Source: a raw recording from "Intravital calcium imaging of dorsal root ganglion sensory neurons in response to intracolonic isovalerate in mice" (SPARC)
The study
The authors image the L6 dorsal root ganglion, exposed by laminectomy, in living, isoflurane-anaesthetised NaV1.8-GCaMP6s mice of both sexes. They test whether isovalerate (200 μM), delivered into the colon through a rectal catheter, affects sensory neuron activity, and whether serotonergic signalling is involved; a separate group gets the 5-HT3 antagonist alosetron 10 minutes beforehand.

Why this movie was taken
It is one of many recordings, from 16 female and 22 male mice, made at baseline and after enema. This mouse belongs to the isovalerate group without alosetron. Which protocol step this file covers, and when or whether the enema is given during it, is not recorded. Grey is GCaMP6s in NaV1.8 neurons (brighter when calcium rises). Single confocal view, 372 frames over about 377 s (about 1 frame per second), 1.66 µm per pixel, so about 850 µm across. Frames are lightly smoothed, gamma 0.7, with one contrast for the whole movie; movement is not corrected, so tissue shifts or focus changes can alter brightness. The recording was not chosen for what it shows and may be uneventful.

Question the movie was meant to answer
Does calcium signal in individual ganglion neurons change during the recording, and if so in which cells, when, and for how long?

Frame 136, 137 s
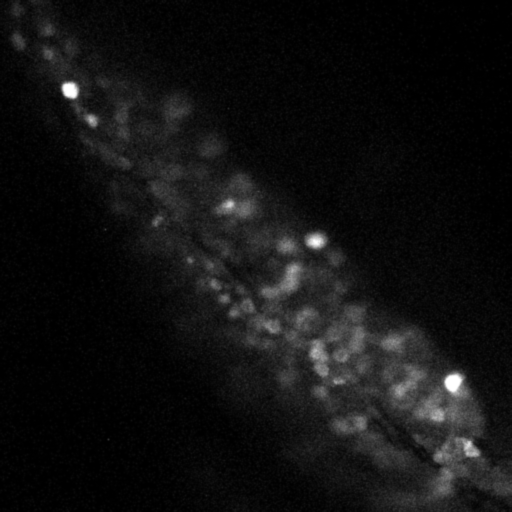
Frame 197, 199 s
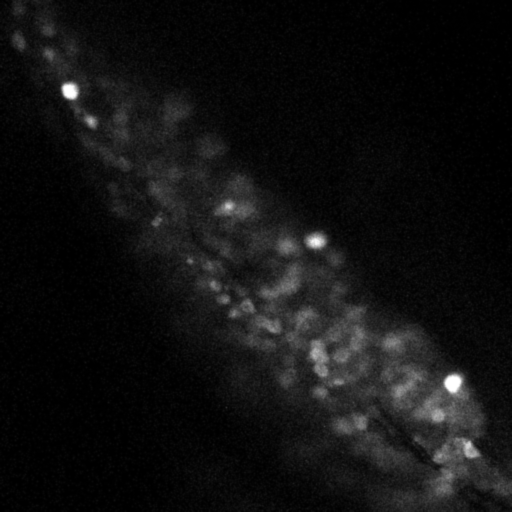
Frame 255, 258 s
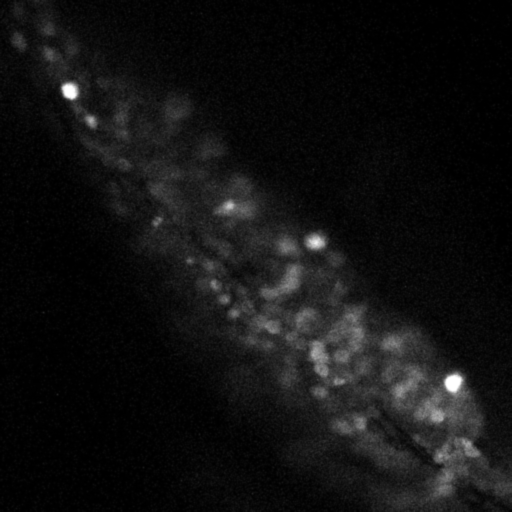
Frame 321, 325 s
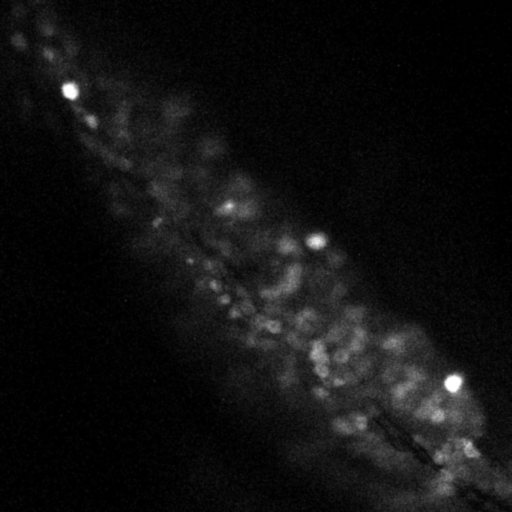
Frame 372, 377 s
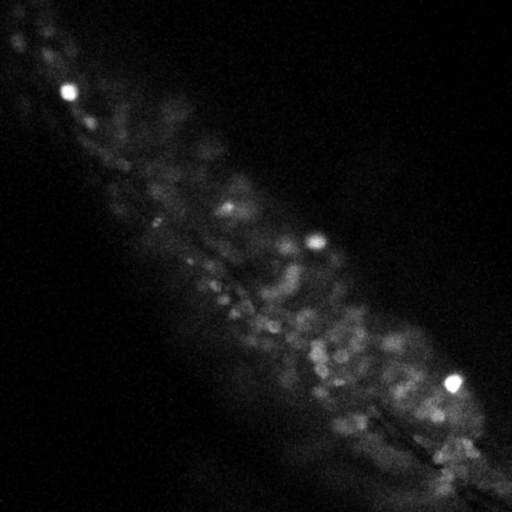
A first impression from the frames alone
Touching neurons fire together, the second peaking about a second later, but one can also fire alone. At 269 s two adjacent somata stand out clearly, whereas at 258 s they merge into the cluster; full-rate notes give a peak lag of about one second and a separate burst of the lower cell at 280 s. The smaller, later rise in the lower cell could mean neuron-glia-neuron coupling, chemical cross-excitation, or a common peripheral input with different conduction or spike counts. Established work describes coupling and cross-excitation in DRG, mainly after injury or inflammation, and the laminectomy could promote it. The lag is about one frame, so part of it could be scan timing or sampling, and scattered light from the brighter cell could add to the lower cell's signal.

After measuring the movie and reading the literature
Neighbouring sensory neurons fire together, without measurable delay
Two touching sensory neurons in one live mouse ganglion lit up together three times across two recordings, one of them also firing without the other twice; the apparent one-second delay is just the second cell's usual slow rise, and why they fire together was not tested.

No test of cause was possible: no stimulus times, blocker or faster imaging. What follows is what the two cells do, in one ganglion of one mouse.

The reader saw two touching neurons flash together, the lower a second later and smaller, and the lower also firing alone. Most of this is in the pixels; the delay, as a delay, is not.

At frame 264 the upper cell (T) jumps to about three times its resting brightness. The lower cell (U) rises in the same frame and peaks one frame later at +83%. A darker bridge separates them, spots beside them stay nearly flat, and when T is bright in Image1 at 87-89, U's plain trace hardly moves. So scatter does not explain U's rise. U fires without T at 276-278 and 161.

The lag dissolves against U itself: one frame before its peak U is at 0.58 of maximum in the joint event, 0.53 alone and 0.48 in Image1 (ratios). At one frame per second onset order cannot be resolved, and a sub-second lead by T remains possible.

In Image1 the same cells, shifted 19 rows and 4 columns, rise together at 78-80 and, weakly in U, at 85-86. In all, T had 3 events, all joined by U; U had 5, of which 3 were joint. Which cell is larger changes, and U's response is smallest when T's is largest, which fits poorly with a simple relay from T to U. Both Image1 joint events lie in a group episode with six other active regions, so shared afferent drive is my leading reading, at about half.

Evidence against it: in the main movie no wider activity accompanied frame 264, distant pairs there are not significantly synchronous, and T was never seen without U. Local coupling predicts that last point too. A third touching cell, L, lights up three frames later, but this was 1 of its 6 events. Across six movies near pairs exceed chance at p < 0.05 in 3, with possible split cells inflating Image1. Chance keeps about a fifth, because only one joint event stands outside a group episode.

The nearest paper opened, PMC12140901, describes adjacent neurons firing together after nerve injury and none in uninjured ganglia. Kim et al. 2016 probably comes closer but could not be opened. The record reports group effects only; the likely source paper was not readable. This is at most one more small example of a known kind of event, mechanism untested.

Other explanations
1. Local coupling or cross-excitation (glial gap junctions, ATP), about 27%. For: T was joined by U in 3 of 3 events; the main-movie event is confined to a touching chain T, U, L; near-pair excess over chance is proportionally larger than for pairs over 100 px in 4 of 6 movies. Against: U fired alone in 2 of 5 events; U's response is smallest when T is largest (Image1 86); peak order varies; near excess is not larger than distant in 2 of 6 movies. No blocker test.

2. Chance, about 20%. Only one joint event lies outside a group episode. The main-movie p of 0.0175 (2 coincidences against 0.28, 3 near pairs) includes L's 3-frame-late event, was examined after the event had been picked, and its U list counted frame 69 (another cell) and missed 161. By arithmetic for T/U alone, 3 U events and a 3-frame window give about 3 x 7 / 372 = 6%.

3. Scattered light, under 2% as the cause of U's main rise. Non-circular check: in Image1 87-89 T is +2.44, +1.96, +1.40 dF/F while U's plain ROI is +0.08, +0.01, +0.05, a spill of roughly 6% or less in intensity. U rose about 60 against T's 80 in main. (Unmixed U near zero at those frames is by construction.) Spill could supply about half of U's small Image1 86 signal, but not frame 85.

4. Movement or focus, under 2%: breathing gives dipoles (residual up to 1.65 px); T and U are compact blobs with multi-frame decay.

5. Scan timing: 17 of 512 rows, about 0.03 s by arithmetic; not needed for the lag.

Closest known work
Nearest paper opened: PMC12140901 (passages). Adjacent DRG neurons fire simultaneously ('clustered firing') after nerve injury, triggered by vessel movement. Same: joint firing of neighbours in live mouse DRG. Different: its authors saw none in uninjured ganglia; this mouse has no reported nerve injury (though a laminectomy), and the group is two or three cells. What is left as new: at most one small example in one mouse without reported nerve injury.

Nearest by title, not opened: Kim et al. 2016 Neuron, 'Coupled activation of primary sensory neurons contributes to chronic pain', PMC5017920 (seen only as a citation). From memory, a lead only: adjacent neurons activate together, rarely in naive mice and more after injury or inflammation. If so, nothing is left as new.

PMC4602093 (passages): review citing Devor and Wall 1990, cross-excitation in DRG of nerve-injured and intact rats, and more glial coupling after colitis.
PMC11024818 (passages): naive satellite glia show no more time-locked calcium responses than chance.
PMC11017743, PMC5106201, PMC9330736: opened by search words; no relevant pair result in the passages found.

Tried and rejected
Scatter for U's main rise: rejected. Motion: rejected. One-second propagation delay: unsupported. Main frame 69 (another cell) and Image1 142 and 364 (weak, diffuse) were not counted.

Withdrawn on re-check: unmixed zeros at main 276-278 and Image1 87-89 as evidence of solo firing or low spill (the footprints came from those frames; plain ROI traces replace them); the statement that distant pairs are in excess generally (pairs over 100 px: p < 0.05 in 4 of 6 movies, not in the main movie or 9-7a); and 'eight' active regions as eight other cells (two are T and U).

Could the processing have made it? The file is a single confocal view, and per-frame traces used no projection or time averaging; T's jump from 5 to 75 in one frame argues against temporal smoothing. Spatial smoothing, gamma (undone approximately) and out-of-focus light can blur neighbours but cannot give the different time courses. The maps average 1-3 frames; counts use every frame. The event was picked by the first reader, so p values are optimistic. Not run: a corrected T/U-only surrogate test and re-merging of split ROIs. Ten searches did not give readable text of the source or of Kim 2016.

